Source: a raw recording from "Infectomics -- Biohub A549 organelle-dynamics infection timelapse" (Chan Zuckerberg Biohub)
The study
Live A549 human lung adenocarcinoma cells carrying fluorescent reporters are filmed on Mantis, a correlative label-free and light-sheet microscope, to follow organelles during flavivirus infection. With this marker, 45 fields received Zika virus at MOI 5 (wells A3, A4, B2, B3, B4) and 9 are uninfected controls (well A2).

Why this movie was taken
It is one of the Zika MOI 5 fields and was not chosen for what it shows; it may be uneventful. Left: fluorescence, green = SEC61B (endoplasmic reticulum), magenta = pAL17 (viral infection reporter). From general knowledge, not the record, such sensors are anchored in the ER and move into the nucleus once cut by the viral protease. Right: label-free phase of the same field, one plane. 0.260 µm per pixel; 57 frames, 30 min apart, from 5 h to 33 h after infection (taking the archive's 'hours post perturbation' as the first frame). Nine frames are empty in the archive and shown black. The fluorescence is a projection that may not span the cells' whole depth, reduced in size, with gamma 0.7; the brightest parts can saturate. Contrast is fixed; bleaching, drift and focus are uncorrected. Fields of one well can overlap.

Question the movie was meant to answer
Do the ER marker, the infection reporter and cell shape change over this period after Zika virus is added, and if so when and in which cells?

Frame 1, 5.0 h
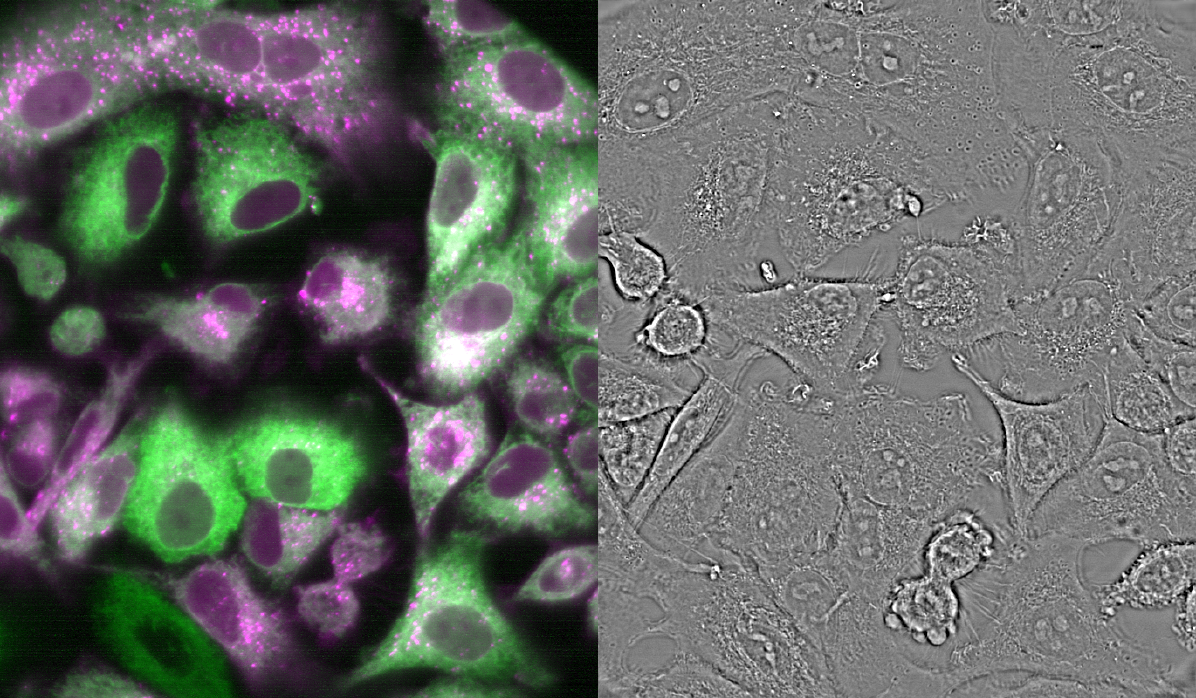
These A549 lung epithelial cells carry SEC61B, a subunit of the ER translocon channel, so the marker traces the ER and the nuclear envelope continuous with it. Zika virus depends on this membrane: in other work, its RNA genome is translated there into a polyprotein, NS2B-NS3 protease and host enzymes cut it, and replication compartments bud into the ER lumen, often reorganizing the network near the nucleus. If pAL17 works like typical ER-anchored sensors, protease cleavage would release its reporter into the nucleus, so the movie tests when each cell makes active protease and whether ER and shape changes follow.

At 5 h most cells look healthy: they are spread and attached, with a lacy ER thinning toward the edges, smooth oval nuclei and clear nucleoli in phase. SEC61B and reporter levels differ greatly between neighbours, probably from unequal expression. The reporter sits in cytoplasmic puncta and juxtanuclear clusters, perhaps Golgi or lysosomes, while many nuclei already hold a weak, even signal. That is probably baseline leakage or out-of-focus light, though early cleavage cannot be excluded, so a rise within each nucleus will be more telling. A few cells are round; one blebbing, paired set may be finishing division, or dying.

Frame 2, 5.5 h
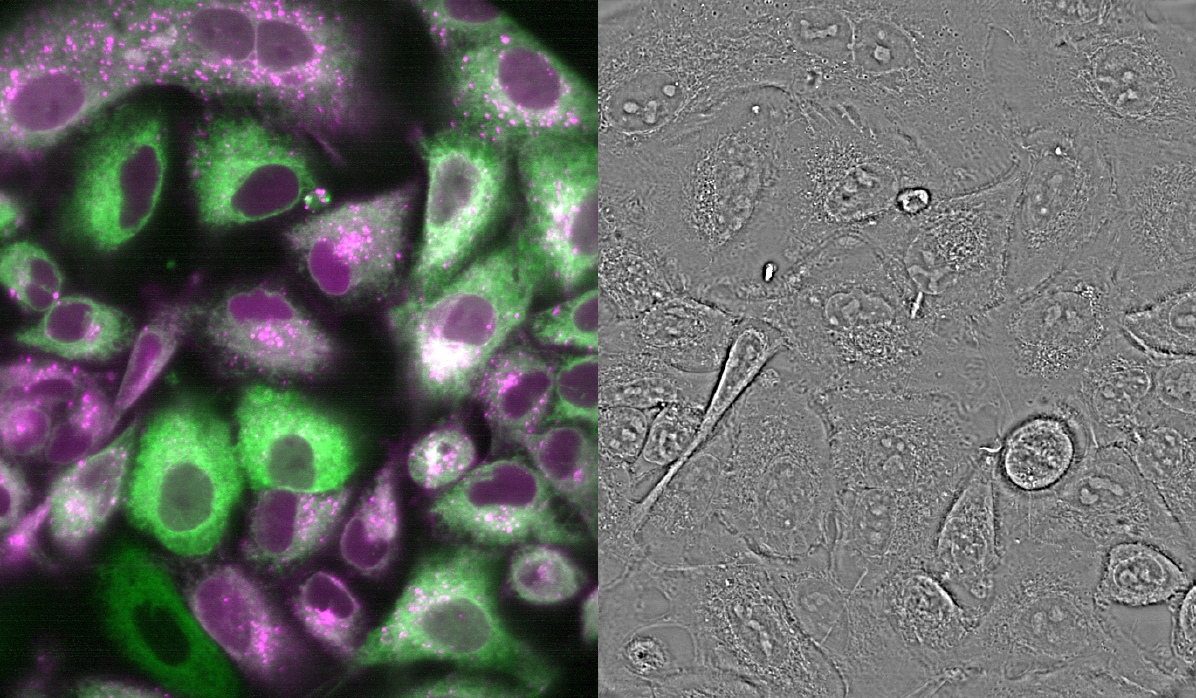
The main activity is the cell cycle, which apparently continues this early after virus was added. The blebbing pair was finishing division rather than dying: each partner has now spread and has a distinct nucleus rimmed by SEC61B. The two round cells at the left edge have likewise become a flattening pair with re-formed nuclei. The even reporter signal is already back in these new nuclei, which probably means a soluble, import-competent pool exists in the cell. That argues against pure out-of-focus light but does not show viral cleavage.

Meanwhile a tapered, attached cell has pulled in its processes and rounded up, lost its clear nuclear outline, and concentrated SEC61B and reporter puncta around a small dark centre. It is probably entering mitosis, though early death is possible; whether it divides will decide.

Elsewhere the lacy ER is unchanged. Two neighbouring cells with indented nuclei look slightly brighter there, too little to call a protease response after one interval.

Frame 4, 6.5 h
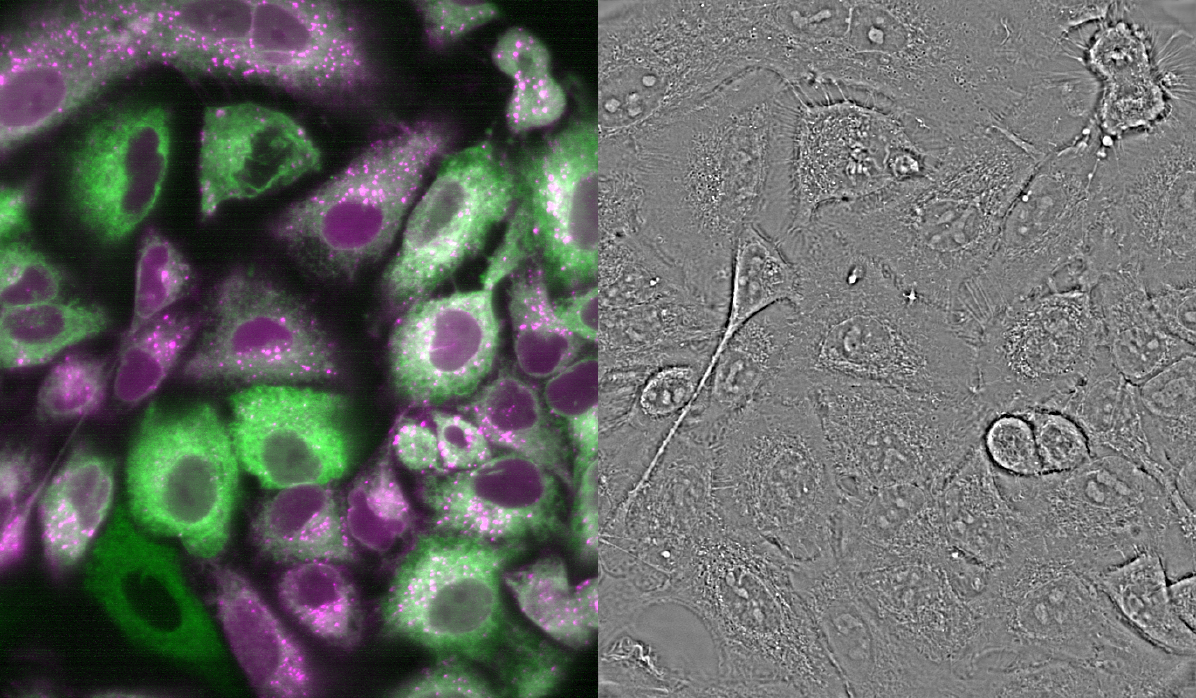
Division still dominates. The cell that rounded at 5.5 h was mitotic: by 6.0 h it had become two round daughters, and now SEC61B surrounds a small nucleus in at least one of them. A spread cell near the upper right edge, its nucleus coarsely granular at 6.0 h, probably from condensing chromatin, is now a dumbbell held by retraction fibres, consistent with cytokinesis.

Another SEC61B-rich cell has contracted at its edges and lost its smooth nuclear boundary. The nuclear reporter has dropped sharply, and SEC61B strands cross the space it occupied. This is probably nuclear envelope breakdown, which would let a soluble reporter mix into the cytoplasm, though early damage is possible; daughters would settle it.

In a bright cell to its lower right, the dense juxtanuclear cluster of SEC61B and reporter has dispersed as the cell body rounded, with its nucleus intact. This might be preparation for mitosis or a local ER rearrangement. No lasting nuclear gain suggests protease activity yet.

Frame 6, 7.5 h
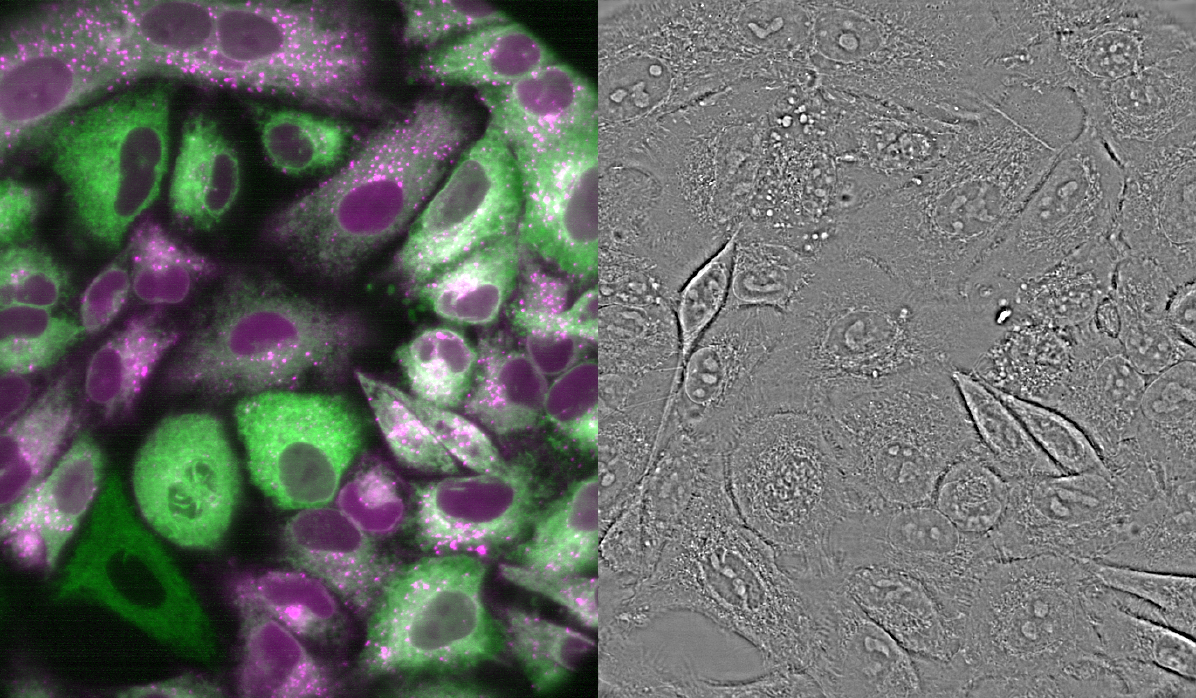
Mitosis remains the dominant activity, and both open cases from 6.5 h are settled: neither was early damage. The SEC61B-rich cell that lost its nuclear boundary split into two ruffled, blebbing daughters by 7.0 h, and by 7.5 h each had re-spread around a smooth nucleus rimmed by SEC61B. The bright cell whose juxtanuclear cluster dispersed rounded up at 7.0 h and is now apparently two cells, each with reporter and SEC61B gathered again beside its nucleus. That cycle fits a Golgi-like compartment fragmenting for division and reassembling, rather than a viral ER rearrangement.

The upper-right dumbbell has also become two flattened cells with reporter-filled nuclei, while the small earlier daughters have stretched into paired spindles. A further SEC61B-rich cell has rounded, and its ER strands now invade a granular nuclear area, so its envelope is probably breaking down.

Nuclear reporter in non-dividing cells shows no clear rise; the changes are explained by division, not protease.

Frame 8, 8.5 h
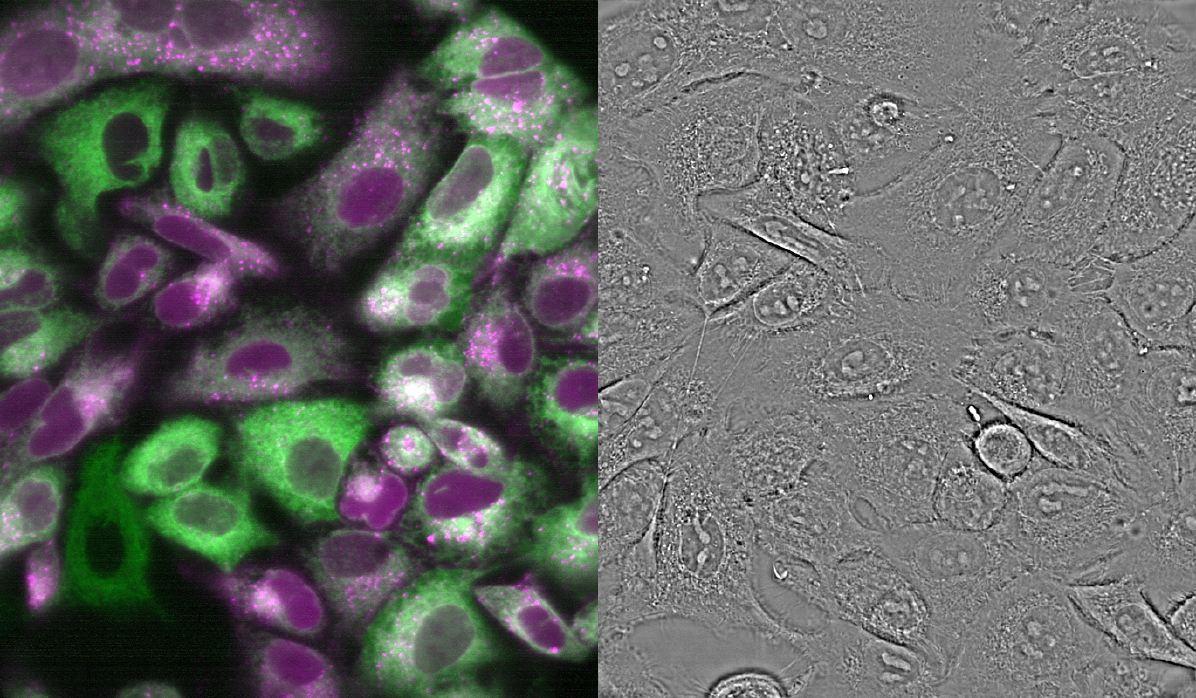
The SEC61B-rich cell has completed mitosis, confirming that its ER strands were crossing a nucleus losing its envelope. By 8.0 h it had split into two compact daughters, each with only a small dark centre inside the ER; by 8.5 h these have flattened around large, SEC61B-rimmed nuclei. Their faint nuclear reporter suggests low expression, with no sign of protease release. A large cell at the right edge may follow, as ER texture and reporter puncta now obscure its nucleus.

The spindle-shaped sisters have diverged. One shortened, then contracted into a small sphere with a phase-bright rim, while its partner stays elongated. Only about 2.5 h after their division, another mitosis is unlikely; probably it is detaching or dying, though it could re-spread. Infection need not be the cause.

Near the paired clusters, one nucleus has gone from oval to three-lobed without a clear nuclear reporter gain, perhaps from mechanical deformation. Other nuclei show no convincing reporter rise.

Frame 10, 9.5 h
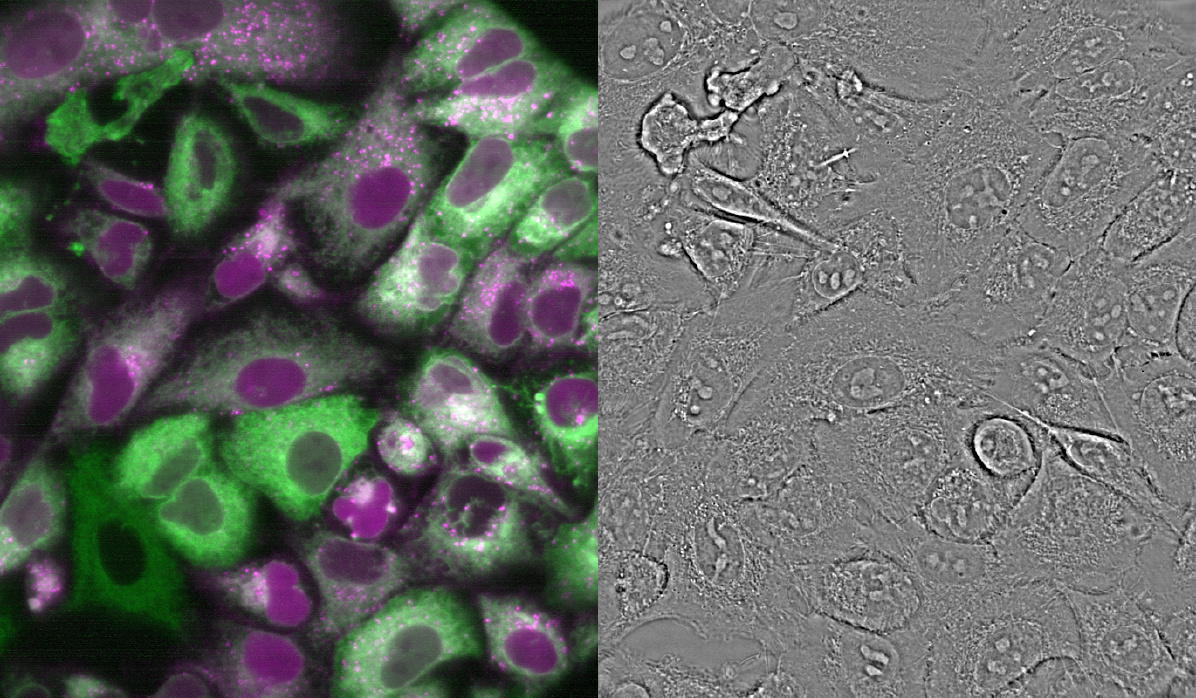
Mitosis is still the main activity. A SEC61B-rich cell near the upper left was spread around a distinct nucleus an hour ago. It has now become two ragged, phase-bright masses joined by a narrow bridge, with no visible nucleus. This fits a blebbing cell in late cytokinesis, since another SEC61B-rich cell here looked equally ragged at 7.0 h and then re-spread as two daughters. Early apoptosis can look similar, so paired nuclei would settle it. Its nucleus held little reporter beforehand, and nothing ties the change to viral protease.

Elsewhere the cell cycle also continues. Beside the small diverged sisters, a nucleus that was full of reporter has gone dark, and SEC61B strands and puncta intrude on it. This again fits envelope breakdown releasing a soluble pool. The large right-edge cell has apparently divided, as two smaller cells with clear nuclei now occupy its place.

The rounded sister remains compact but intact, so its fate is still open. Non-dividing nuclei show no convincing reporter gain: in two cells at the upper right the nuclear-to-cytoplasmic ratio is 0.97 and 0.84, little changed from 8.5 h.

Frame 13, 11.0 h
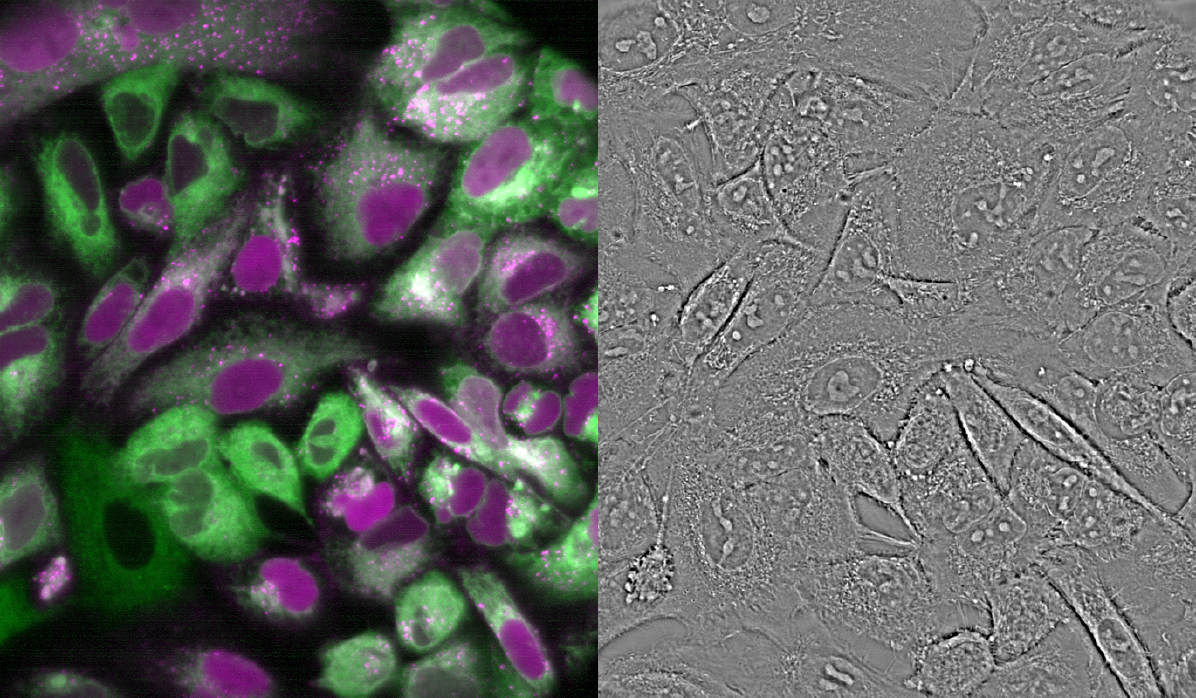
Reporter now begins to accumulate in the nuclei of cells that are not dividing, the first sign here of viral protease activity. In a SEC61B-rich cell at the upper right, the nuclear-to-cytoplasmic ratio rises from 0.84 at 9.5 h to 1.7 at 11.0 h, and in its spread neighbour from 0.97 to 1.5. Each nucleus stays intact and brightens while its cytoplasm dims, which thickness or focus alone would not produce. The field median goes from about 1.0 to 1.45, whereas uninfected cells stay near 1. In other work, a similar sensor started moving about 8 h after dengue infection (PMC9640912).

Mitosis continues alongside. The ragged SEC61B-rich cell near the upper left has divided, and both daughters have spread around SEC61B-rimmed nuclei. The rounded spindle sister has re-attached, so no clear death stands among the cells followed. The cell whose nucleus had gone dark yielded two daughters with refilled nuclei by 10.5 h, and a right-edge neighbour behaved similarly; a soluble pool re-entering rebuilt envelopes explains these. The large SEC61B-rich cell in the middle split by 11.0 h, as did another near the bottom. Some new nuclei are lobed or crossed by SEC61B, perhaps from incomplete reassembly.

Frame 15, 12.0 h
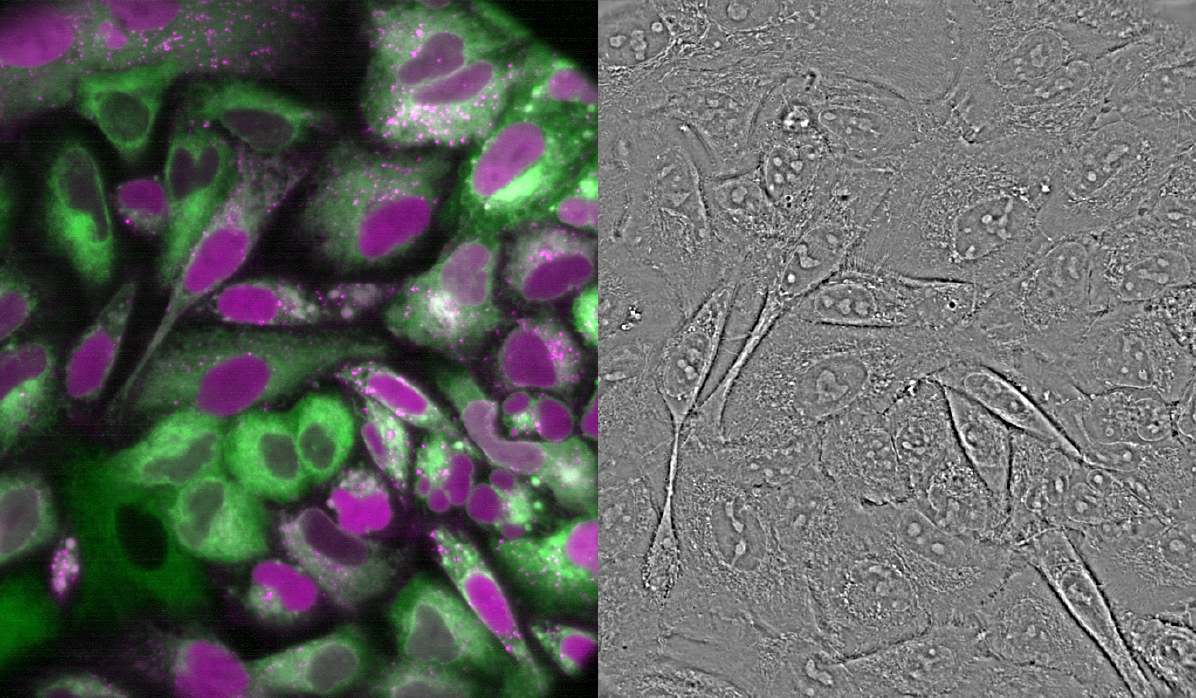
Protease cleavage is probably now under way in much of the field, as reporter keeps moving into interphase nuclei. The median nuclear-to-cytoplasmic ratio reaches about 2.0, from 1.45 at 11.0 h, and roughly 70% of measured nuclei exceed 1.5; uninfected cells at this age stay near 0.9. No cell appears to enter mitosis, so envelope breakdown and refilling do not explain it.

Nuclei and ER change shape too. In the two cells with dense juxtanuclear clusters, lobed nuclei have become sets of rounded lobes, some apparently separate, arranged around bright SEC61B patches. The upper-right SEC61B-rich cell packs SEC61B into a dense mass against one side of its nucleus. In other work, Zika gathers ER into a replication compartment beside the nucleus (PMC13517270), clustered on one side of it in most infected A549 cells by 24 h (PMC13288479); that is the likeliest reading of the masses. The lobing is less telling, because uninfected A549 nuclei here are also often lobed or notched.

The SEC61B-rich daughters have smoother nuclei than at 11.0 h, favouring transient reassembly over damage. Tapered cells are migrating; one has moved its nucleus toward a puncta-rich process, and two others draw out long tails.

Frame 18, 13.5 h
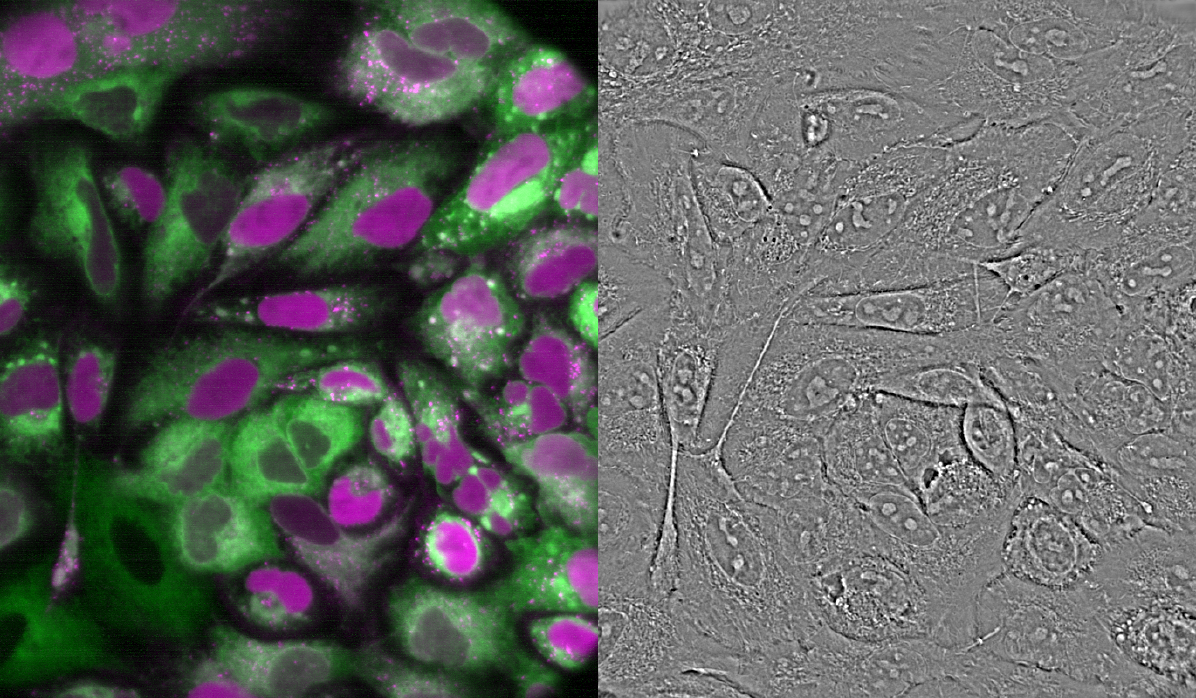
Reporter transfer deepens while some cells contract. The median nuclear-to-cytoplasmic ratio is now about 2.9; in the two upper-right cells followed it is 3.5 and 4.1, up from 2.2 and 2.4 at 12.0 h, while uninfected nuclei stay near 0.9. The spindle-shaped cell at the lower right shows the order of events: its nucleus was already strongly reporter-rich at 12.5 h while its long processes were out, and only by 13.0 h did it withdraw them and round up. Rounding adds brightness by thickening the cell, but the nuclear enrichment came first, as cleavage predicts. Its nucleus remains distinct, leaving early mitosis, detachment and damage open. One of the two small spindle cells nearby has also shortened.

The bent sausage nucleus broadened by 12.5 h and is now compact, supporting reversible squeezing or pulling. In contrast, the lobed nuclei around SEC61B-rich patches persist, and two other cells keep nuclei indented beside reporter clusters.

To their upper right, a cell has rounded its outline, loosened its juxtanuclear cluster and gained SEC61B-bright blobs around a more lobed nucleus. It might be preparing for mitosis, or remodelling its ER.

